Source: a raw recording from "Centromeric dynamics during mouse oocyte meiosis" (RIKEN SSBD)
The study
A collection of confocal time-lapses of mouse oocytes in meiosis, made to follow SUMO, PIAS ligases, Sgo2 and PP2A at centromeres, and centromeric cohesion.

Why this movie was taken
It is one of several recordings of oocytes expressing mNeonGreen-PIAS(dn)-Rec8f(nc)-CENP-C, a dominant-negative PIAS tethered to kinetochores through what is, by its name, a non-cleavable Rec8 fragment. Companion movies use a fragment that is, by its name, cleavable. Left panel: green is mNeonGreen on the fusion, magenta is H2B-mCherry (chromosomes), as a maximum projection of 10 planes 2.6 µm apart. Right panel: transmitted light, middle plane only. 161 frames, about 5.86 min apart, 0 to 937.1 min; 0.119 µm per pixel, field 30 µm. The stage at the first frame is not recorded, and no treatment time is given. Field jumps are probably microscope re-centring. Images are smoothed, gamma 0.8, with fixed contrast per channel, so a weak channel may show mostly background; bleaching is uncorrected. One frame is missing and black. Depth is lost in the projection.

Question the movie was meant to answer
How do the chromosomes behave over time in an oocyte expressing this fusion, and where and when, if at all, is its green signal detectable?

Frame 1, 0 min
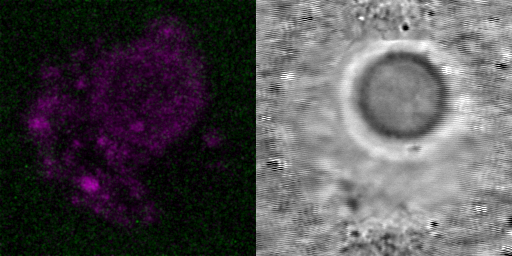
This is a fully grown mouse oocyte still held in meiotic prophase I, its nucleus (the germinal vesicle) intact. Transmitted light shows one large, smooth nucleolus, about 10 µm across, in clear granule-free nucleoplasm, with granular cytoplasm beyond it. H2B-mCherry marks decondensed chromatin draped over the nucleolus and spread through the nucleoplasm, with a few brighter clumps that are probably chromocentres, where pericentromeric heterochromatin clusters. No individual bivalents can be made out. H2B is dim, perhaps because the reporter is still accumulating.

Normally, Cdk1 activation breaks down the nuclear envelope, the nucleolus disassembles and chromatin condenses into 20 bivalents, which a spindle aligns. At anaphase I, separase cleaves Rec8 cohesin along the arms so that homologues part, while Sgo2-PP2A keeps centromeric Rec8 dephosphorylated and uncut, holding sister chromatids together until meiosis II. SUMO ligases of the PIAS family act at centromeres too; here the CENP-C part should carry dominant-negative PIAS to kinetochores, with a linker that separase should not be able to cut, so the block should persist through anaphase I.

mNeonGreen shows no centromeric foci above noise, so the fusion is either not yet made or too sparse to detect. Whether it disturbs alignment, segregation or cohesion cannot be judged before maturation resumes.

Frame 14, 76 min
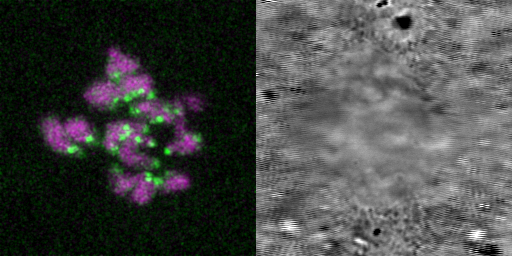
The oocyte has resumed meiosis: chromatin is already gathering into strands at 41 min, and between 41 and 47 min the germinal vesicle breaks down and its nucleolus vanishes. Until then the nucleus stays intact, so Cdk1 activation probably crossed its threshold shortly before. By 76 min the H2B-mCherry mass has resolved into compact, partly overlapping bivalents, as in early prometaphase I. H2B brightens as chromatin compacts, so its earlier dimness probably owed much to decondensation, not only to slow accumulation.

The fusion becomes detectable just after breakdown: mNeonGreen shows no foci at 47 min, faint ones at 53 min and brighter, discrete ones by 59-76 min, near chromosome ends, as expected for kinetochores of telocentric mouse chromosomes. Envelope loss may admit a cytoplasmic pool, or M-phase kinetochores may bind CENP-C better; ongoing translation could also contribute.

Many foci now face the cluster's interior with arms outward, probably because a central, unlabelled microtubule mass is organising the chromosomes. Condensation proceeds despite the fusion; alignment and cohesion remain untested.

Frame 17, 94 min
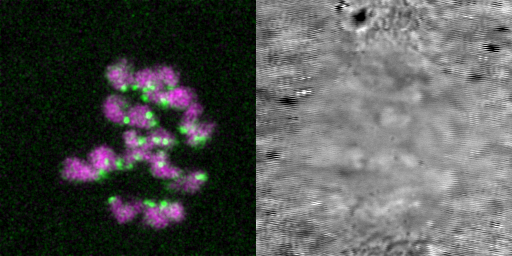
The oocyte is still in early prometaphase I, with its bivalents being rearranged but not yet aligned. About 50 min after germinal vesicle breakdown, the lowest group of bivalents is set apart by a clearer chromatin-free gap, and the upper bivalents also resolve somewhat better. The set as a whole still spans about 20 µm, with no plate or clear spindle axis.

At the edges, kinetochores keep facing inward: the upper and lower bivalents carry their mNeonGreen foci on the inner side, with arms outward. This persistence supports organisation around a central microtubule mass. In other mouse oocytes, growth of that mass spreads bivalents over its surface before bipolarity, and arm-pushing forces act on them; either could widen the gaps here, though rotation seen in projection could too.

The fusion stays concentrated in discrete foci, and their summed mNeonGreen signal rises by about a third after 76 min, so kinetochores are probably still loading it, although better separation of overlapping foci may contribute. The brightest foci saturate the display, so the rise may be larger. The fusion's effect on alignment or cohesion remains untested.

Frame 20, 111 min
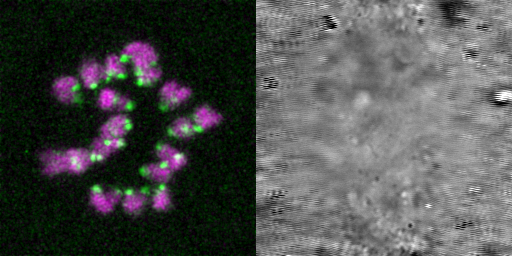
The bivalents are spreading off the centre of the set and into an incomplete ring, about an hour after germinal vesicle breakdown. Centrally overlapping bivalents part by 105 min, and by 111 min an irregular chromatin-free space runs through the set, although a chain of bivalents still projects inward on one side. The set widens only modestly, to about 21 µm, so the main change is redistribution rather than general expansion.

Around much of this space, mNeonGreen-marked kinetochores face inward and arms outward, now on the flanks as well. This strengthens the case for an unlabelled central microtubule mass. In other mouse oocytes, bivalents on such a mass gather into a "prometaphase belt" around the forming spindle; this may be an early one seen partly end-on, but the projection could also flatten a shell.

The fusion remains in discrete foci without a clear rise, and its presence does not prevent this rearrangement. No compact metaphase plate has formed, and cohesion remains untested.

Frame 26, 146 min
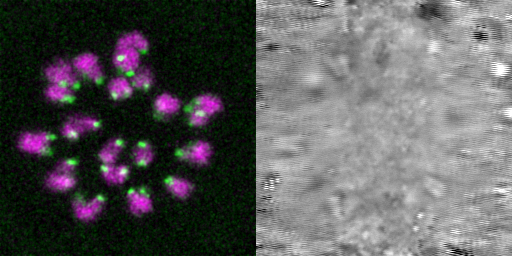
The oocyte continues prometaphase I by separating its bivalents further, while some homologous centromeres begin to splay apart. The inward chain breaks up between 117 and 129 min and the crowded flank cluster splits, so by 146 min roughly the expected 20 bivalents can be picked out, despite some overlap. The set now spans about 24 µm.

Peripheral bivalents keep mNeonGreen-marked kinetochores inward and arms outward, several forming a V whose two tips probably are homologous centromeres still linked through chiasmata. Inner bivalents are oriented more variably; from 135 min one carries foci at opposite ends, about 3 µm apart, perhaps an early pull from opposing microtubules, though biorientation is unproven. These inner bivalents may lie above or below the microtubule mass, so a shell fits as well as the end-on belt proposed earlier.

The fusion stays kinetochore-bound without clear further loading. Bivalents show no obvious premature separation, so arm cohesion seems intact; centromeric cohesion through anaphase remains untested.

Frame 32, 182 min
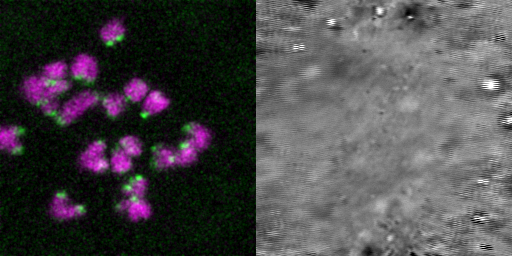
The oocyte is still in prometaphase I, but its bivalents begin to rearrange faster about two hours after germinal vesicle breakdown. Until 164 min they largely keep the ring-like layout; by 182 min several have gathered into irregular clusters with an oblique chromatin-free gap between them, while one has moved further out. No plate has formed. Reshaping of the microtubule mass toward bipolarity could do this, though rotation of a shell could contribute.

The bivalent with foci at opposite ends strengthens the idea of early opposing pull: its ends, faintly marked by mNeonGreen, go from about 3 to 5 µm apart, mostly after 164 min, with H2B continuous between them. Arm cohesion and chiasmata would resist such a pull, although tilting into the projection plane or overlap could exaggerate the stretch. Most outer kinetochores still face inward, so this is not yet general.

The fusion persists at kinetochores; some inner foci look weaker by 182 min, which bleaching or depth might explain. No homologues have clearly separated.

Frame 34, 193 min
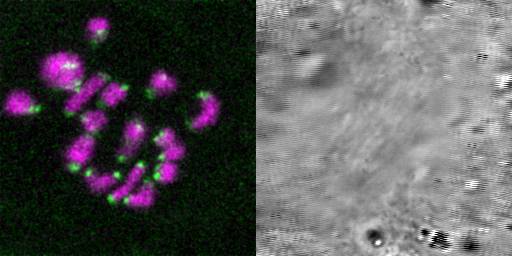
The oocyte is probably turning its microtubule mass into a bipolar spindle, about 2.5 h after germinal vesicle breakdown. At 182 min one bivalent was clearly stretched; it now spans about 6 µm. A second, thinner one near the lower edge is drawn out to about 5 µm between bright mNeonGreen foci, and a shorter neighbour also carries foci at opposite ends. All three lie along roughly the same oblique axis, which chance tilting or overlap explains poorly, so homologous kinetochores are probably being pulled toward opposite poles. Faint streaks in transmitted light run roughly parallel, perhaps reflecting spindle fibres.

Biorientation is far from general: a lower V-shaped bivalent spreads its foci along a different direction, and several outer kinetochores still face inward. The lower bivalents crowd together into an arc, mostly after 187 min, but no plate forms.

Continuous H2B between the stretched ends suggests that chiasmata and arm cohesion withstand this pull despite kinetochore-bound fusion.

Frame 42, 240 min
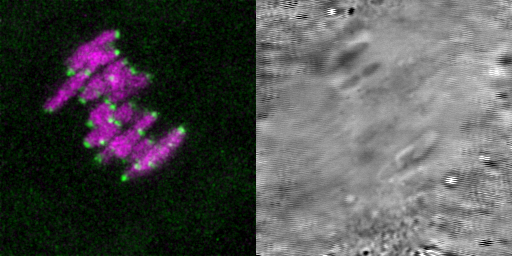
The oocyte now gathers its bivalents across a bipolar spindle and reaches late prometaphase I, about 3 h 15 min after germinal vesicle breakdown. Congression is progressive: by 199 min many bivalents share the oblique axis seen earlier, by 211-217 min most form a central band while a few lag on one side, and by 234 min the last conspicuous straggler has left its outlying position. This supports the bipolarity inferred at 193 min, as do transmitted-light striations parallel to that axis.

mNeonGreen foci now lie mainly along both faces of the band, so most homologous kinetochores are probably bioriented, although overlap prevents pairing them all. The plate remains immature: it bends sharply at 234 min, then straightens into a stepped band with one bivalent offset poleward. Several bivalents stretch to about 6-8 µm yet stay continuous in H2B, so chiasmata and arm cohesion are evidently resisting spindle tension.

The kinetochore-bound fusion therefore does not prevent congression; centromeric cohesion remains untested before anaphase.

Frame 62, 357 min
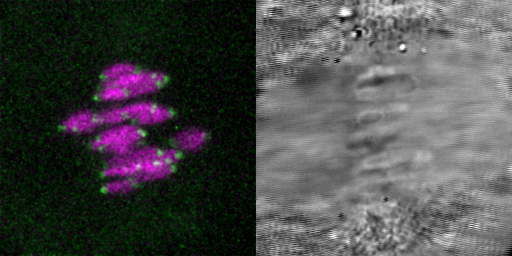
The oocyte turns its spindle during late prometaphase I without settling its bivalents into a tight metaphase plate, about 5 h 10 min after germinal vesicle breakdown. Bivalent long axes and spindle striations in transmitted light swing together from oblique to nearly horizontal, mostly after 316 min, so the whole spindle probably rotates.

Alignment proves less stable than I implied at 240 min. A bivalent juts poleward on one side at 252-275 min, and by 281 min bivalents sit off the band on both sides. At 357 min two still lie about 6-7 µm off the midplane, toward opposite poles. Each has mNeonGreen foci near both ends, so they are probably intact, off-centre bivalents rather than separated homologues. Uneven kinetochore pulls or attachment correction could displace them; a fusion effect is possible, but cannot be assigned without a control.

The fusion stays at kinetochores, but its foci dim by roughly a third from 240 min while mNeonGreen in the surrounding cytoplasm rises by about as much. Bleaching of a slowly exchanging kinetochore pool while new fusion is translated, or gradual release of the fusion, could explain this; loss of the whole pool could not. No anaphase has begun, so centromeric cohesion remains untested.

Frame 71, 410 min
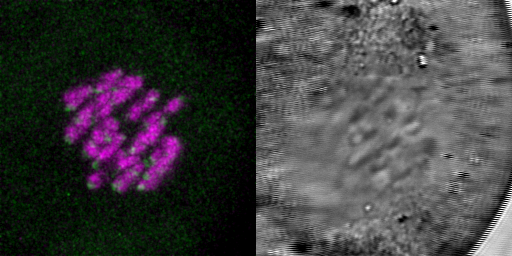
The oocyte first tightens its bivalents into a more metaphase-like plate, then turns the spindle again, about 6 h after germinal vesicle breakdown. The off-centre bivalents are largely drawn back by 387-392 min, when most of the set spans about 9-10 µm along the spindle axis and mNeonGreen-marked kinetochores line both faces. This supports the view that they were intact bivalents undergoing position or attachment correction.

Alignment then loosens modestly by 398 min, and by 410 min bivalents and transmitted-light striations both swing to a steep oblique angle. Bivalents now appear spread over a broader area, probably because the spindle also tilts in depth, though renewed misalignment could contribute. The main gaps run alongside bivalents rather than across their middles, which argues against anaphase.

The oocyte edge comes into view, consistent with spindle migration toward the cortex, but re-centring prevents certainty. The fusion's foci go on weakening, by about a third between 357 and 410 min, while H2B and cytoplasmic mNeonGreen hold roughly steady. The fading is therefore gradual and precedes anaphase; tilt may add to it at 410 min.

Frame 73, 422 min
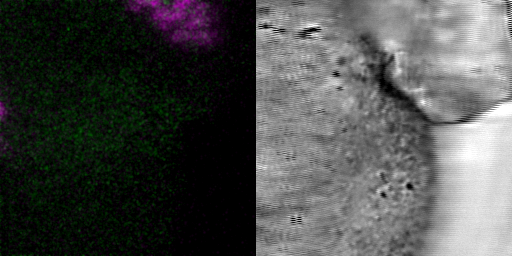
The oocyte enters anaphase I about 6 h after germinal vesicle breakdown, between 410 and 416 min. Elongated bivalents give way to roughly 35-40 short H2B-marked bodies spread over about 23 by 16 µm. This exceeds 20 bivalents merely turned end-on and suits up to 40 separated, partly overlapping homologues, so separase has probably cleaved arm cohesin despite the fusion. The best-isolated bodies each hold about 2-3.5% of the H2B signal, nearer the 2.5% expected of a whole homologue than the 1.3% of a single chromatid, so most sisters are probably still paired.

The bodies lie in two partly overlapping, ring-like groups about 10-12 µm apart, one with brighter H2B and mNeonGreen foci, perhaps because it lies nearer an imaged plane. Two homologue sets on a steeply tilted spindle would look like this, and the spindle seemed to be tilting at 410 min, although disordered segregation remains possible.

By 422 min the field has jumped. One chromosome mass lies within a lobe beyond a deep surface cleft and another sits at the oocyte-side field edge, suggesting first polar body formation. That is surprisingly fast, so a pause in recording or a neighbouring cell remains possible.

mNeonGreen foci persist on many chromosomes at 416 min, compatible with a non-cleavable linker, but are undetectable on the partly captured, blurred chromatin at 422 min.

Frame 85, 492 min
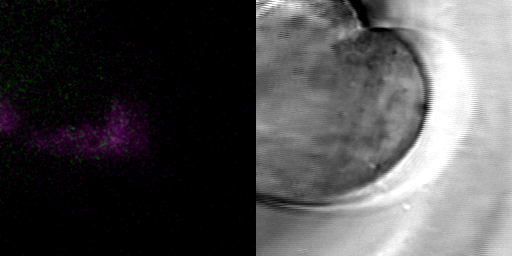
The oocyte divides its chromosomes into two cells and keeps a chromosome-containing first polar body. At 428 min both sets are briefly in view, about 20 µm apart: one in the lobe, the other at the field edge on the oocyte side. The lobe persists for 70 min and a cleft still borders it at 492 min. This favours polar body formation over a transient bulge, though completed abscission is not visible and a neighbouring cell is not excluded.

Within the lobe, H2B-marked chromatin forms a ring about 13 µm across at 433 min, perhaps chromosomes left around a spindle remnant. By 445-457 min the ring lengthens to more than 18 µm, its sides converge at 469 min, and by 480-492 min it is a thin, clump-ended band running to the field edge. Turning edge-on would narrow it but not lengthen it, so the ring probably also deforms.

mNeonGreen is diffuse in the adjoining, probably oocyte, cytoplasm, but a few weak foci also lie on the polar body ring, clearest at 439 min, so some fusion probably stays at kinetochores through anaphase I. Later the chromatin is too blurred to distinguish fusion loss from poor detection. The oocyte's own set is out of view or unidentifiable after 428 min, so its centromeric cohesion remains untested.

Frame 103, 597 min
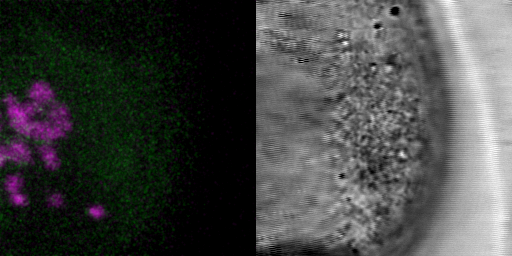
The oocyte's own chromosomes come back into view, condensed but only partly captured at the field edge, about 3 h after anaphase I. As the view moves from polar body to oocyte, a dark boundary separates the two cells within one envelope, which favours a first polar body over a neighbouring cell.

At 597 min H2B-marked chromosomes form a ring-like cluster about 7-8 µm across, with smaller bodies trailing up to 13 µm from its centre. Most lie in granule-free cytoplasm, probably a meiosis II spindle zone. Many normal mouse oocytes would be building a metaphase II plate by now. Delayed congression could explain the outlying bodies, as could early loss of centromeric cohesion, because single chromatids cannot biorient; a plate tilted toward the viewer could look like the ring. Overlap and the cropped edge prevent counting or telling chromatids from sister pairs.

mNeonGreen is mostly diffuse in the cytoplasm, with faint patches over some chromosomes from about 521 min that barely exceed cytoplasmic noise by 597 min. Foci had already been fading before anaphase I, and much of the set is out of view, so this does not show that the fusion has left kinetochores.

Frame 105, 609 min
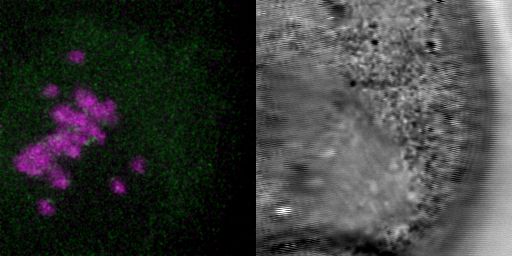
The oocyte does form a meiosis II plate-like band, but part of its chromosome set stays off it, about 12 min after the cropped view at 597 min. With more of the set in view, most H2B-marked chromosomes form a slightly bent band about 13-15 µm long, still within granule-free cytoplasm. Its ring-like part opens into this band by 603 min; a spindle turning its plate edge-on could explain that better than congression alone, given the 6 min interval.

Five small bodies lie about 4-8 µm off the band, on both sides, so they are probably displaced toward opposite spindle poles, though no spindle is labelled. Each covers only about 3 µm², against 5-7 µm² for isolated homologues at 416 min. Unpaired chromatids held by one pole, after premature loss of centromeric cohesion, would fit this size and position, but small, uncongressed sister pairs remain possible.

mNeonGreen is mostly diffuse, yet several weak foci stand out above cytoplasmic noise within the band at 603-609 min, so some fusion is still at kinetochores.

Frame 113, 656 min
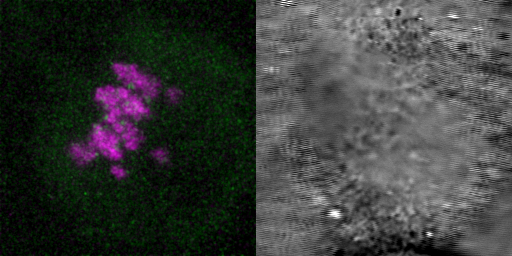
The oocyte brings its most distant stray chromosomes back toward the meiosis II plate but does not settle into a tight alignment. Two or three small H2B-marked bodies lie roughly 8-14 µm from the band on one side at 615-633 min, with another toward the opposite side at 615 min, and one remains about 11 µm out at 638 min; by 650 min none is seen that far out. Recapture by spindle microtubules is likely, though loss from the imaged depth or overlap could hide some.

The band loosens at 627 min, then narrows, yet at 656 min small bodies still lie beside it, about 3-7 µm away. This shifting membership suggests unstable attachments. The strays typically carry about 2.5% of the visible H2B signal, whereas isolated bivalents in prometaphase I carried 5-6%, near the 5% expected for one of 20. Half that share is what a single chromatid should have, so early loss of centromeric cohesion is the better reading, although loss of signal in depth could shrink a sister pair.

Small mNeonGreen foci lie among the chromosomes, clearest at 627 min, so some fusion persists at kinetochores, weakly. No anaphase II is visible.

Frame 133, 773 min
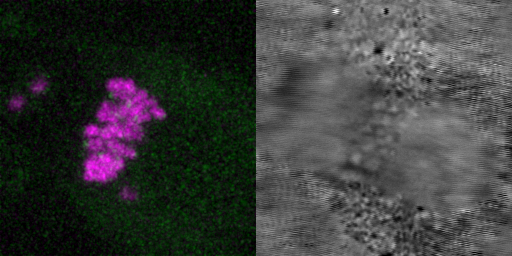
The oocyte remains in a meiosis II metaphase-like state about 6 h after anaphase I, holding most chromosomes in a band while a few keep straying poleward. The return seen at 650 min was therefore only temporary. At 685 min four H2B-marked bodies lie about 7-12 µm off one side of the band and a fifth sits on the other; by 703 min none is far out. Strays then appear on both sides at 709-715 min, about 8.5 and 12 µm out on one side at 732 min, and about 11 and 12 µm out on the other at 773 min. They lie roughly along the axis of faint transmitted-light striations, so they are probably near the spindle poles.

The main band is broadest at 691 min, perhaps through tilt, then narrows by 715 min and stays about 14-16 µm long. Its persistence suggests opposing attachments for most chromosomes. The strays keep the size and roughly 2.6% H2B share seen earlier, about half that of a sister pair, which supports unpaired chromatids over a passing alignment delay. In other mouse eggs, acute loss of Rec8 frees single chromatids that scatter on the metaphase II spindle (PMC12618256). Individual bodies cannot be tracked, and dimming in depth remains a caveat.

Small mNeonGreen foci at 715 min, including one beside a stray, support weak kinetochore retention of the fusion. No anaphase II is visible.

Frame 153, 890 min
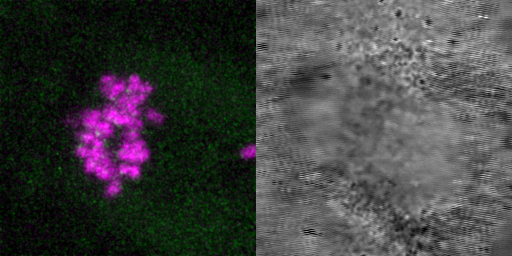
The oocyte stays in an unsettled metaphase II-like state, about 8 h after anaphase I, repeatedly losing and recovering chromosomes at its plate. At 779-785 min a double-sized H2B-marked body lies 8-9 µm out on one side, probably the two strays of 773 min side by side, and a single one lies on the other; all are recovered by 797-802 min. Strays at 814-849 min lie mainly on the second side, up to about 10 µm out, and at 855-861 min on both.

None is far out at 873 min, but one chromosome then runs outward: about 9 µm from the band at 879 min, 12.5 µm at 884 min and 16 µm at 890 min, near or beyond the clear zone's edge. If this is one body it moves steadily at about 0.6 µm/min, which suggests a pull from one pole rather than chance drift.

The main band loosens at 791 min, tightens by 832 min, loosens again, then opens into a ring-like arrangement at 890 min. Spindle tilt probably exposes a hollow plate. The upper chromosomes remain joined across the gap, so this is not clear anaphase II.

Continued instability fits unpaired chromatids alternating between pole attachments, as the strays' half-sized H2B share suggests, but uncorrected sister pairs could behave similarly. Weak mNeonGreen foci among the chromosomes suggest that a little fusion still persists at kinetochores.

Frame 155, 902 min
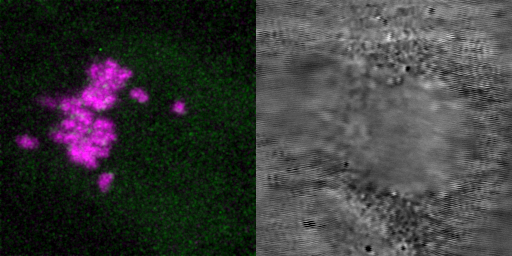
The oocyte recovers one distant chromosome while others leave its meiosis II plate, so chromosomes are moving independently rather than separating together. If it is the same body, the H2B-marked stray comes from about 16 µm off the band at 890 min to 14 µm at 896 min and 11 µm at 902 min. This puts it back in the clear zone, so it probably regained spindle attachment.

A body on the same side drifts out to about 6.5 µm, and a fragment at the band's lower end becomes detached. A new stray appears about 8 µm out on the opposite side, either leaving the plate or entering the imaged depth. Meanwhile the gap in the band narrows, then closes, which strengthens the case against anaphase II; spindle tilt probably contributes.

Such two-way traffic fits unpaired chromatids switching attachments, but unstable sister pairs could do the same. Faint mNeonGreen spots remain among the chromosomes, with one possibly at an end of the lower detached body.

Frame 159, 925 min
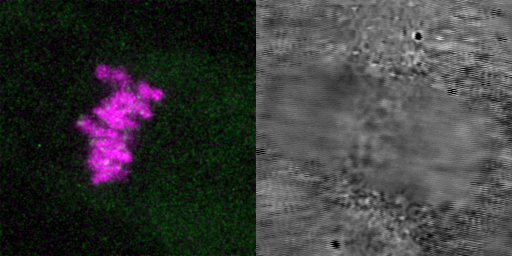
The oocyte now gathers its meiosis II chromosomes back to the plate from both sides, about 8.5 h after anaphase I, without locking them there. By 908 min no H2B-marked body lies more than about 5 µm off the band, and the lower fragment has rejoined its end. If the 11 µm stray is among the recovered bodies, it moved at roughly 1 µm/min, plausible for microtubule-driven congression, although tilt or depth could shorten its apparent distance.

Alignment still fluctuates: single bodies sit about 4 µm off the band at 914 and 920 min, and at 925 min none is clearly isolated, but the upper end splays into projecting bodies. Some look two-lobed, which fits either sister pairs or neighbouring chromatids, so cohesion loss remains unproven.

Weak mNeonGreen foci persist along the band, and one caps the poleward tip of a protruding chromosome at 925 min, as expected for a kinetochore pulled toward a pole. The chromosomes converge rather than part, so anaphase II has not begun.

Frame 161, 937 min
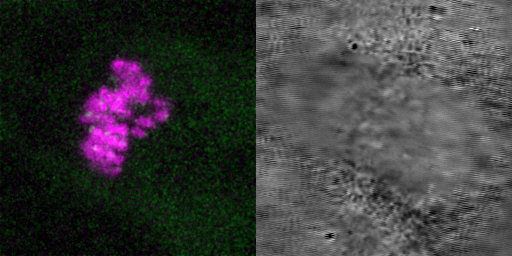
The oocyte loosens its meiosis II plate again as recording ends, about 8.7 h after anaphase I, so the gathering at 925 min was temporary. At 931 min several H2B-marked bodies peel off one face, and by 937 min they form a curved chain reaching about 6 µm from the band's centre around a gap. A protruding chromosome on the opposite face draws in, then a similar protrusion reappears. The chain may be chromosomes losing balanced attachment, or spindle tilt exposing a hollow plate, as suspected at 890 min. With most chromosomes still in a band about 14-15 µm long, this is not anaphase II.

Unfertilised mouse oocytes normally arrest at metaphase II, so absent anaphase says little about the fusion. Persistent strays with about half the H2B share of a sister pair fit weakened centromeric cohesion, but chromatids are not resolved directly and no control is shown. Weak mNeonGreen foci remain, mainly along the band, about a quarter as bright as in prometaphase I but about two thirds as bright as just before anaphase I.

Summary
This oocyte carries out meiosis I and then holds its chromosomes in meiosis II. Cdk1 activation normally dissolves the germinal vesicle, a spindle biorients the bivalents, and separase removes arm cohesin while centromeric cohesin is protected. Here the germinal vesicle breaks down at 41-47 min, and the chromatin condenses into bivalents. Their kinetochores first face a central, unlabelled zone, probably a microtubule mass (76-182 min). Stretched bivalents sharing one axis mark bipolarity by about 193 min, and most bivalents congress by 240 min. Some bivalents later lie poleward (281-357 min), then realign by 387-392 min as the spindle turns.

Anaphase I probably begins between 410 and 416 min, when bivalents give way to some 35-40 smaller bodies in two overlapping ring-like groups, probably the two homologue sets on a tilted spindle. At 428 min one set lies in a lobe, probably the first polar body, and the other on the oocyte side. From 609 to 937 min most of the oocyte's chromosomes hold a meiosis II plate-like band, while a few repeatedly leave and others return; one runs out to about 16 µm at 879-890 min and seems to come back. No anaphase II is visible.

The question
The movie answers this partly. mNeonGreen is undetectable at centromeres until 47 min, faintly focal at 53 min, and clearly at kinetochores from 59-76 min. Foci are brightest at about 100-150 min, then fade steadily to well under half by 410-416 min. Weak foci remain on the polar body chromosomes at 439 min and on the oocyte's chromosomes from 603 min to the end, over a rising diffuse cytoplasmic signal.

Bivalents condense, congress and apparently separate in anaphase I, so the fusion does not block these steps. The meiosis II plate remains unstable. Most strays carry about 2.6% of the visible H2B signal, against 5-6% for isolated bivalents in prometaphase I, so many are probably single chromatids, which points to lost centromeric cohesion. This is indirect: chromatids are not resolved and signal may be lost in depth. Strays also appear in companion oocytes with either linker, and none of these is a control without the dominant-negative PIAS, so an effect of the fusion cannot be established.

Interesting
1. The fusion appears at kinetochores only with germinal vesicle breakdown. It may be excluded from the nucleus, or bind better in M phase. The timing is fairly certain, the cause is not. Test: hold oocytes in prophase with a PDE3 inhibitor, with and without a nuclear localisation signal on the fusion.

2. Kinetochore foci fade gradually through meiosis I, before separase acts, and drop only modestly further by meiosis II. Companion oocytes with the cleavable or the non-cleavable linker also fade before anaphase, so cleavage is unlikely to be the main cause. Bleaching of a slowly exchanging pool, CENP-C turnover or release could explain it. I am confident of the course, not of its cause. Test: image oocytes at different light doses, measure recovery after bleaching one kinetochore, and tag both ends of the fusion.

3. Meiosis II chromosomes stray repeatedly on both sides of the plate. Their half-sized H2B share favours single chromatids switching poles over sister pairs with unstable attachments. The straying is clear, and cohesion loss is likely but unproven. Test: label centromeres and microtubules, make chromosome spreads, and compare with a tethered PIAS control lacking the dominant-negative mutation.

